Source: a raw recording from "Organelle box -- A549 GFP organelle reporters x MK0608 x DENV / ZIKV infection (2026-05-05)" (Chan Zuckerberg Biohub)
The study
Live human lung adenocarcinoma A549 cells carry one GFP organelle marker and one mCherry virus reporter. Wells combine MK-0608, an inhibitor of viral genome replication, or its solvent DMSO with no infection, dengue (DENV) or Zika virus.

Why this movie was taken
It is one of 16 fields of well C3, uninfected with 30 µM MK-0608; uninfected DMSO fields (well C2) are the comparison. Nobody chose it for what it shows. Top left: GFP-TOMM20, mitochondrial outer membrane. Top right: label-free phase, one plane. Bottom left: mCherry pAL40, a DENV infection sensor; from general knowledge, such sensors are anchored in the endoplasmic reticulum and move into the nucleus once cut by viral protease. No virus was added here. Bottom right: merge, GFP green, mCherry magenta. Spinning-disk confocal, 0.353 µm per pixel; 4 frames at 0, 6, 12 and 18 h after the first. GFP is a maximum projection that may not span the whole cell depth. Fluorescence is reduced in size, gamma 0.7, fixed contrast; bright parts can saturate. Bleaching, drift and focus are uncorrected. Cells can move, divide or detach unseen between frames; fields of one well may overlap and are not independent replicates.

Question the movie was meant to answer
In uninfected cells given MK-0608, do the mitochondria, the cell layer and the sensor signal change over 18 h, and how?

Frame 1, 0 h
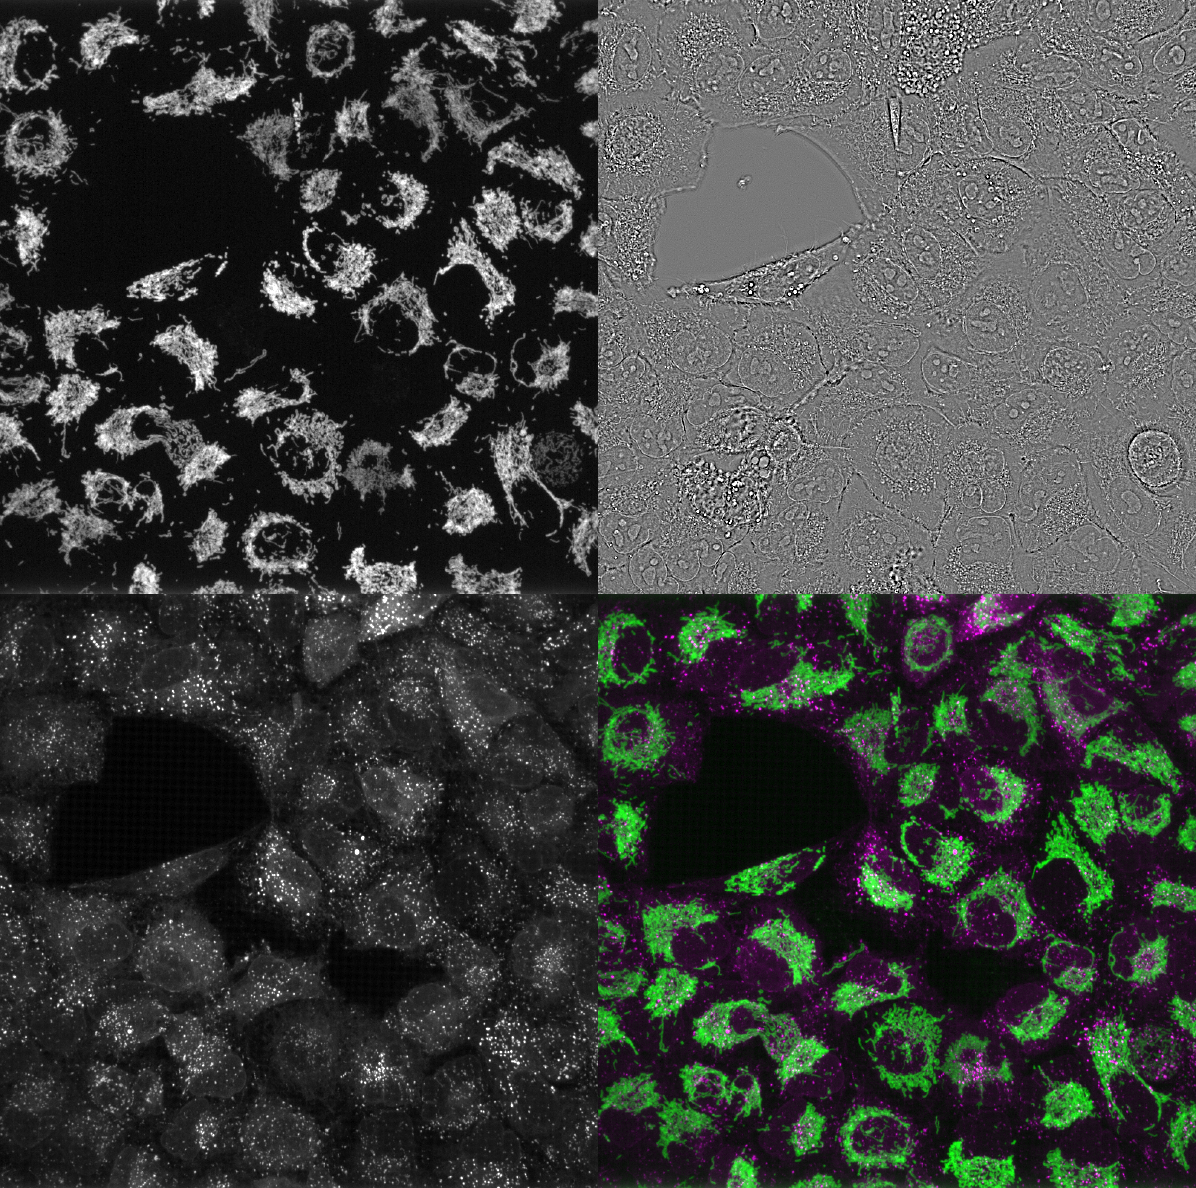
These A549 cells form an epithelial sheet in which each cell runs a tubular mitochondrial network, outlined by GFP-TOMM20, a subunit of the outer-membrane protein import complex. Fusion, fission and transport along microtubules normally keep such networks remodelling. The mCherry sensor should stay on ER membranes unless viral protease cuts it and frees it to enter the nucleus, as in a related reporter (PMC9640912). MK-0608 is a nucleoside analogue aimed at the viral polymerase; without virus, this well asks whether the drug alone disturbs the cells. The triphosphate of the related 2'-C-methyladenosine stops RNA elongation by mitochondrial RNA polymerase in vitro (PMC3499576), so mitochondria are a sensible place to look.

The sheet is nearly confluent, with one cell-free gap of about 3,000 µm² bordered by spread cells and an elongated cell that carries refractile vesicles. Most mitochondria form dense tubular crescents or rings around nuclei, with a few short pieces at the periphery, so there is no widespread fragmentation. The sensor is hazy in the cytoplasm and concentrated in puncta, without the clear nuclear accumulation expected after cleavage; the puncta are probably mCherry held in lysosomes or aggregates. Some areas show almost no signal from either marker although phase shows cells there, so expression probably varies.

One cell is probably in mitosis: it has rounded up on retraction fibres, shows no nuclear outline or nucleoli, and spreads its dim mitochondria around a small central clear space. The vesicle-packed cell at the sheet's margin still holds a tubular mitochondrial ring, and tubules also persist beneath a granular clump, so neither looks clearly dead. Time since dosing is unknown, so this is not necessarily a pre-drug baseline.

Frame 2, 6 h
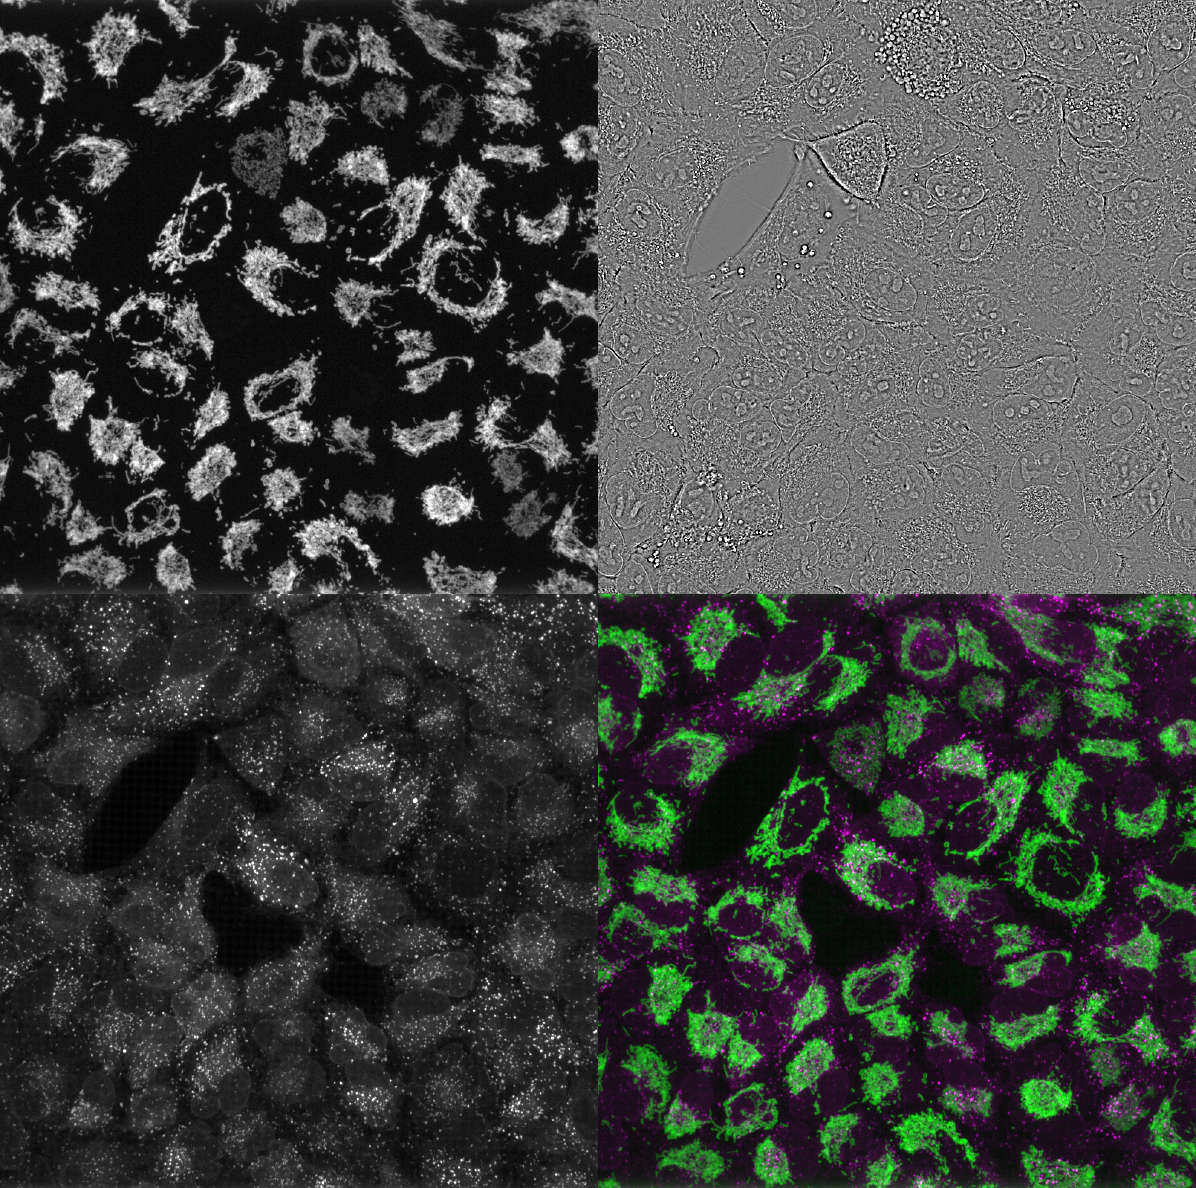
The sheet is closing its gap while the mitochondrial networks stay intact. In 6 h the opening shrinks from about 3,000 to about 1,000 µm², leaving a slit. The elongated, vesicle-bearing cell at its border has flattened and spread inward: a broad cell with the same refractile vesicles and the same weak sensor now lies there. Actin-driven lamellipodia at a free edge usually power such spreading, so these cells evidently keep their motility in the drug.

Most cells still hold tubular crescents or rings around the nucleus. The flat cell's tubules look thicker, and a compact, bright-edged neighbour has dim, grainy mitochondria; it may be rounding for division or losing adhesion. The rounded cell seen earlier is gone, and two spread cells with equally dim mitochondria lie close together in its place, which fits a completed division, although the split itself fell between frames. The granular clump has also gone; spread cells with tubular mitochondria and scattered vesicles lie there now, which argues against wholesale death at that spot.

The sensor remains cytoplasmic and punctate without clear nuclear accumulation. Its brightest puncta look somewhat weaker, perhaps through turnover, bleaching or focus. Sensor-dark patches persist where phase shows cells, supporting uneven expression.

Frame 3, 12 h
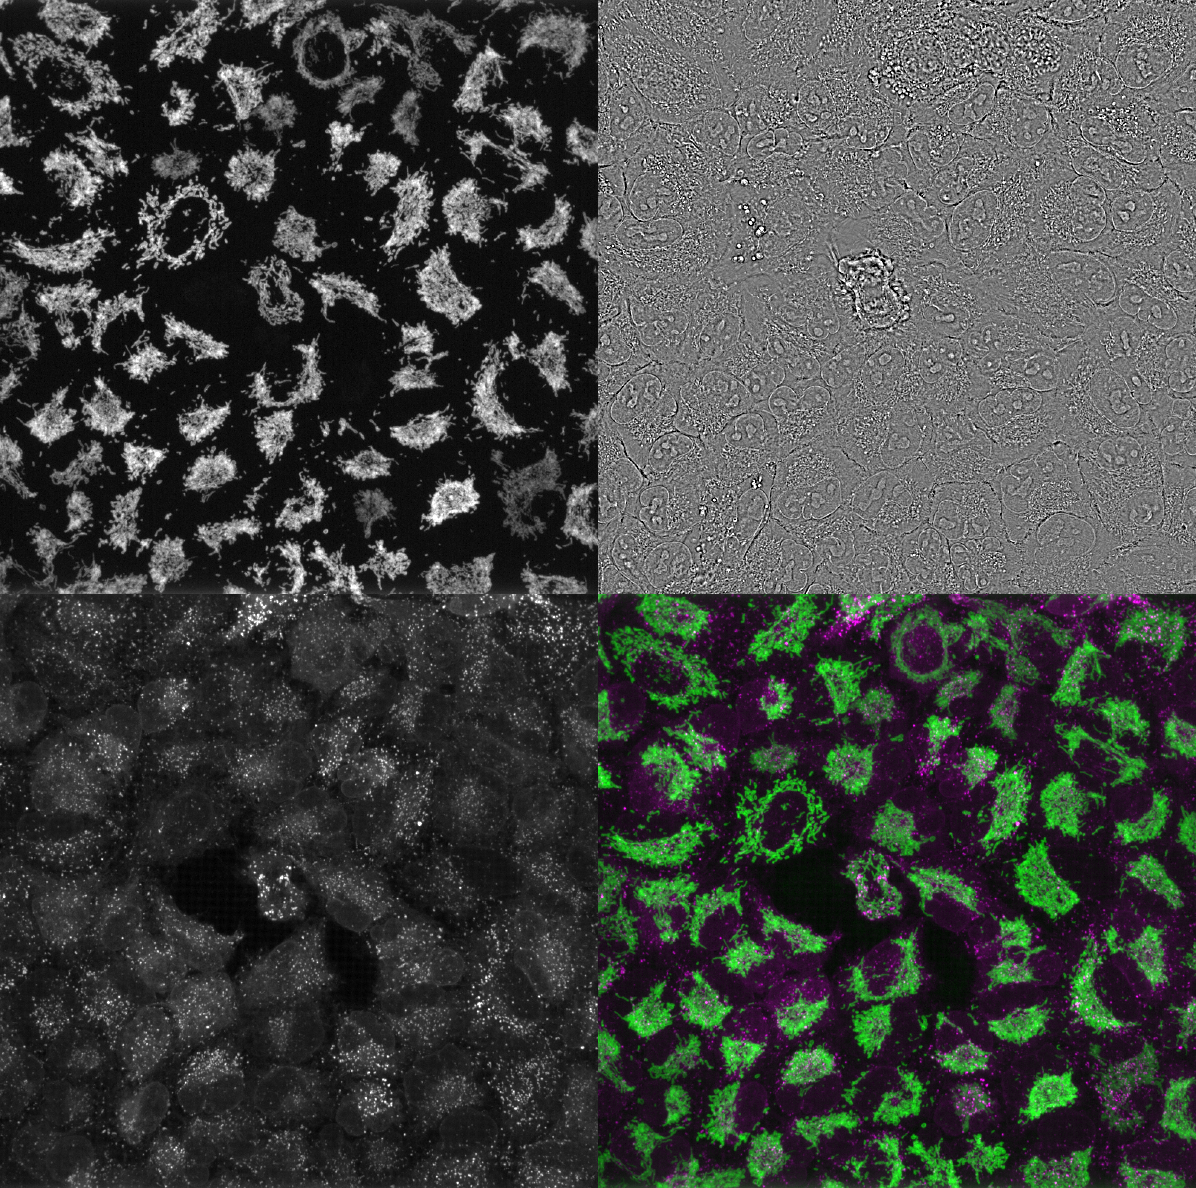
The sheet has now sealed its gap: phase shows cells across the former slit, and the sensor-dark opening there is gone. The flat, vesicle-bearing cell remains at the closure site, so its spreading probably helped. Two sensor-dark patches persist under cells in phase, consistent with cells expressing little or no sensor.

The compact, bright-edged cell is no longer recognisable. Two smaller cells with similarly dim mitochondria now lie nearby, so it may have divided rather than detached, though any division fell between frames.

Farther into the sheet, a cell is probably caught dividing. It has contracted into a refractile, blebbing body with two lobes joined at a broad waist, and both its tubular mitochondria and its sensor puncta extend into the two lobes. Cortical blebbing with a waist is common around anaphase and cytokinesis, when the actomyosin cortex contracts, and sharing mitochondria between lobes would supply both daughters. Its bright puncta suggest it is the puncta-rich spread cell seen there at 6 h. Retraction or early death could also cause blebs, but the paired lobes and tubular mitochondria fit them less well.

Elsewhere networks stay mostly tubular. The flat cell's ring has loosened into shorter pieces, probably local fission or spreading, without sheet-wide fragmentation. The sensor still shows no clear nuclear accumulation, as expected without viral protease.

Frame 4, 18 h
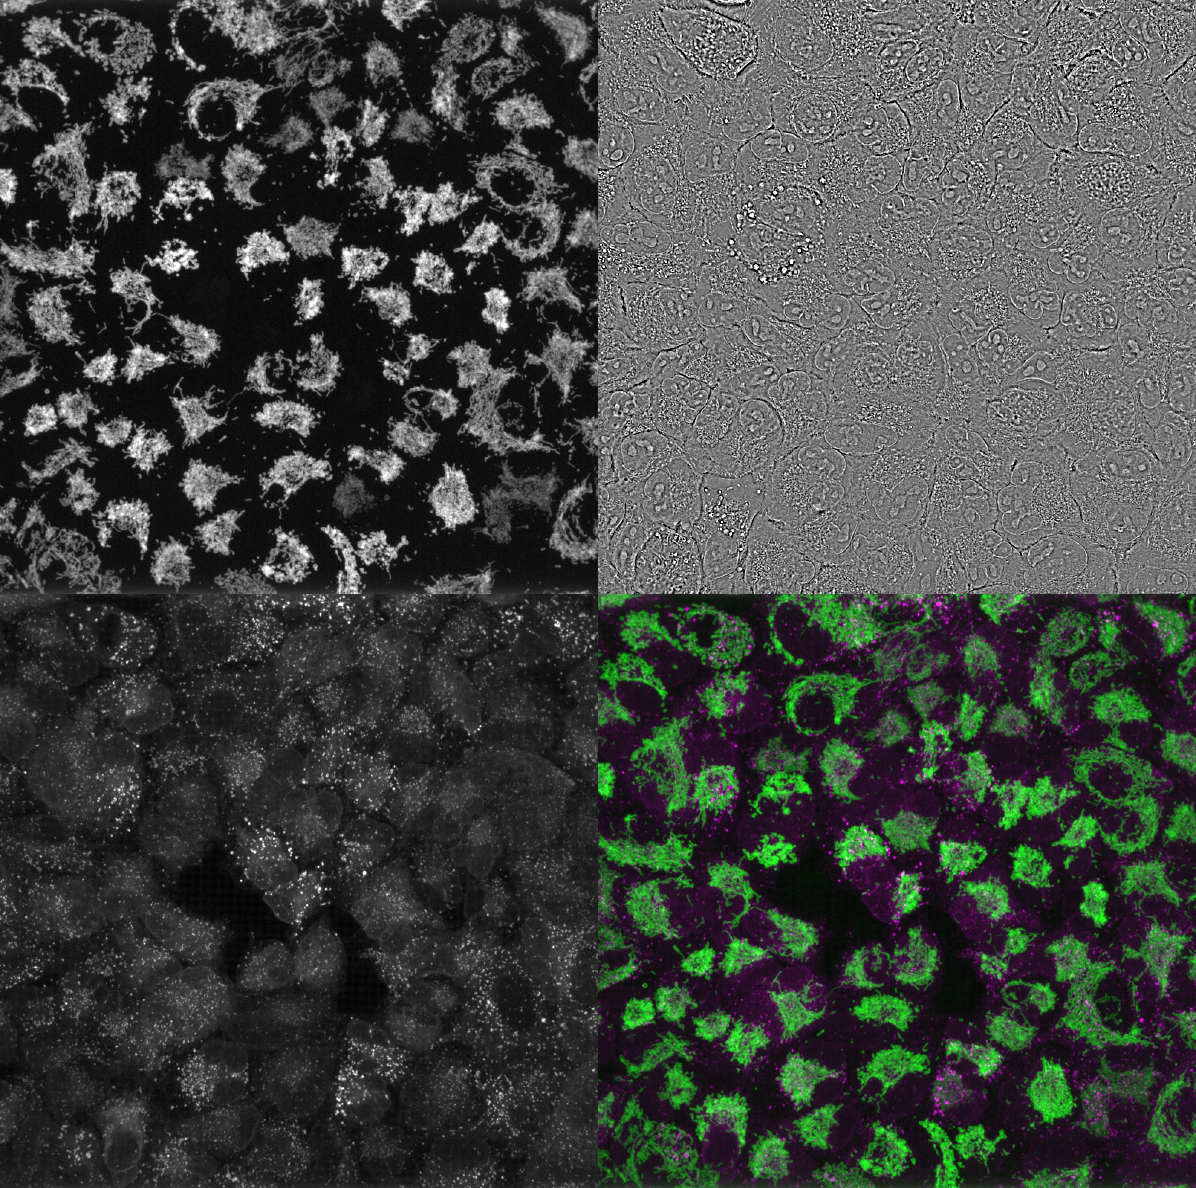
The sheet keeps proliferating in MK-0608, and the flat, vesicle-bearing cell at the closed gap is among the cells that have apparently divided. Two nuclei with nucleoli now lie where it had one, separated by a fine boundary, and the sensor outlines two adjoining cells. The two bright, chunky mitochondrial clusters sit on the outer sides of these nuclei, one per daughter, so its ring was most likely partitioned rather than collapsed. Vesicles surround both nuclei, roughly 30 to 40 in the phase plane against about 20 before; storage, vacuolation or a change of focal plane could add them, and one lineage cannot implicate the drug.

Where the contracted, two-lobed cell sat, two adjacent puncta-rich cells now lie spread, as if sharing its sensor puncta, which supports the reading that it was dividing. The cell with a U-shaped mitochondrial network is also replaced by two side-by-side cells, another likely division. Near the sheet's margin a compact, bright-edged cell has a bar-like space free of mitochondria and sensor and no clear nuclear outline; it may be in mitosis.

Elsewhere mitochondria remain tubular, often as compact perinuclear patches among crowded cells. The sensor shows no clear nuclear accumulation, and its dark patches persist under cells. MK-0608 therefore causes no obvious sheet-wide collapse over 18 h, but subtle effects need the DMSO comparison, and TOMM20 shape does not report respiration or mitochondrial transcription.

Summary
A549 cells keep an epithelial sheet whole by spreading into open space and dividing, while fusion, fission and microtubule transport normally maintain their mitochondrial networks. At 0 h the sheet surrounds one cell-free gap of about 3,000 µm². Bordering cells narrow it to about 1,000 µm² by 6 h and cover it by 12 h, with a vesicle-bearing cell flattening from an elongated shape at the closure site. Division adds cells: a rounded, probably mitotic cell at 0 h gives way to a dim-mitochondria pair at 6 h; a blebbing, two-lobed cell at 12 h, probably caught dividing, gives way to two puncta-rich cells at 18 h; and between 12 and 18 h the vesicle-bearing cell and a neighbour with a U-shaped network are each replaced by a pair.

TOMM20 outlines mostly tubular networks throughout. Its signal covers about 27% of the field at 0 h and 34% at 18 h, as expected when cells are added. Single networks look somewhat smaller after 0 h, but show no steady further compaction. The sensor stays cytoplasmic and punctate without clear nuclear accumulation. Its brightest puncta weaken steadily while its diffuse haze does not.

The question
The movie answers partly. The cell layer clearly changes: its gap closes between 0 and 12 h and cells are more crowded at 18 h, so the drug stops neither spreading nor, by all appearances, division. Mitochondria show no sheet-wide fragmentation or collapse. The sensor shows no clear nuclear accumulation in any frame, as expected without viral protease.

Three DMSO fields show the same directions: open space shrinks, TOMM20 coverage rises and sensor puncta dim by a similar or slightly larger fraction. None of these trends therefore needs the drug. The DMSO fields began less crowded, and one well per condition cannot show a small drug effect or exclude one. That needs replicate wells at matched density and functional assays, since TOMM20 shape does not report respiration.

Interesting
1. The vesicle-bearing cell apparently divides between 12 and 18 h, leaving refractile vesicles around both daughters and one chunky mitochondrial cluster in each. I am fairly sure of the division, less sure that vesicle number truly rises, because phase shows one plane. Lipid storage or vacuolation could explain the vesicles; a different, vesicle-packed cell at the sheet's margin thins out its vesicles by 12 h, so there is no common trend. Neutral-lipid and lysosome dyes, with frequent imaging in both solvents, would test it.

2. Some cells show almost no signal from either marker, and their dark patches persist for 18 h. Only a faint signal, barely above empty background, remains in the GFP channel; weak expression or autofluorescence could give it. Shared transgene silencing or unlabelled cells could explain the patches; the overlap is fairly certain, the cause is not. Sorting these cells and genotyping both inserts would decide. Such cells would be missed in infection counts.

3. Sensor puncta dim while the haze holds, with or without the drug. Uniform bleaching alone would dim both, so turnover of the puncta, or bleaching offset by new synthesis in the haze, is possible. I am fairly sure of the trend and unsure of cause. Imaging some wells only at 18 h would test bleaching, and a lysosome dye would test where the puncta sit.

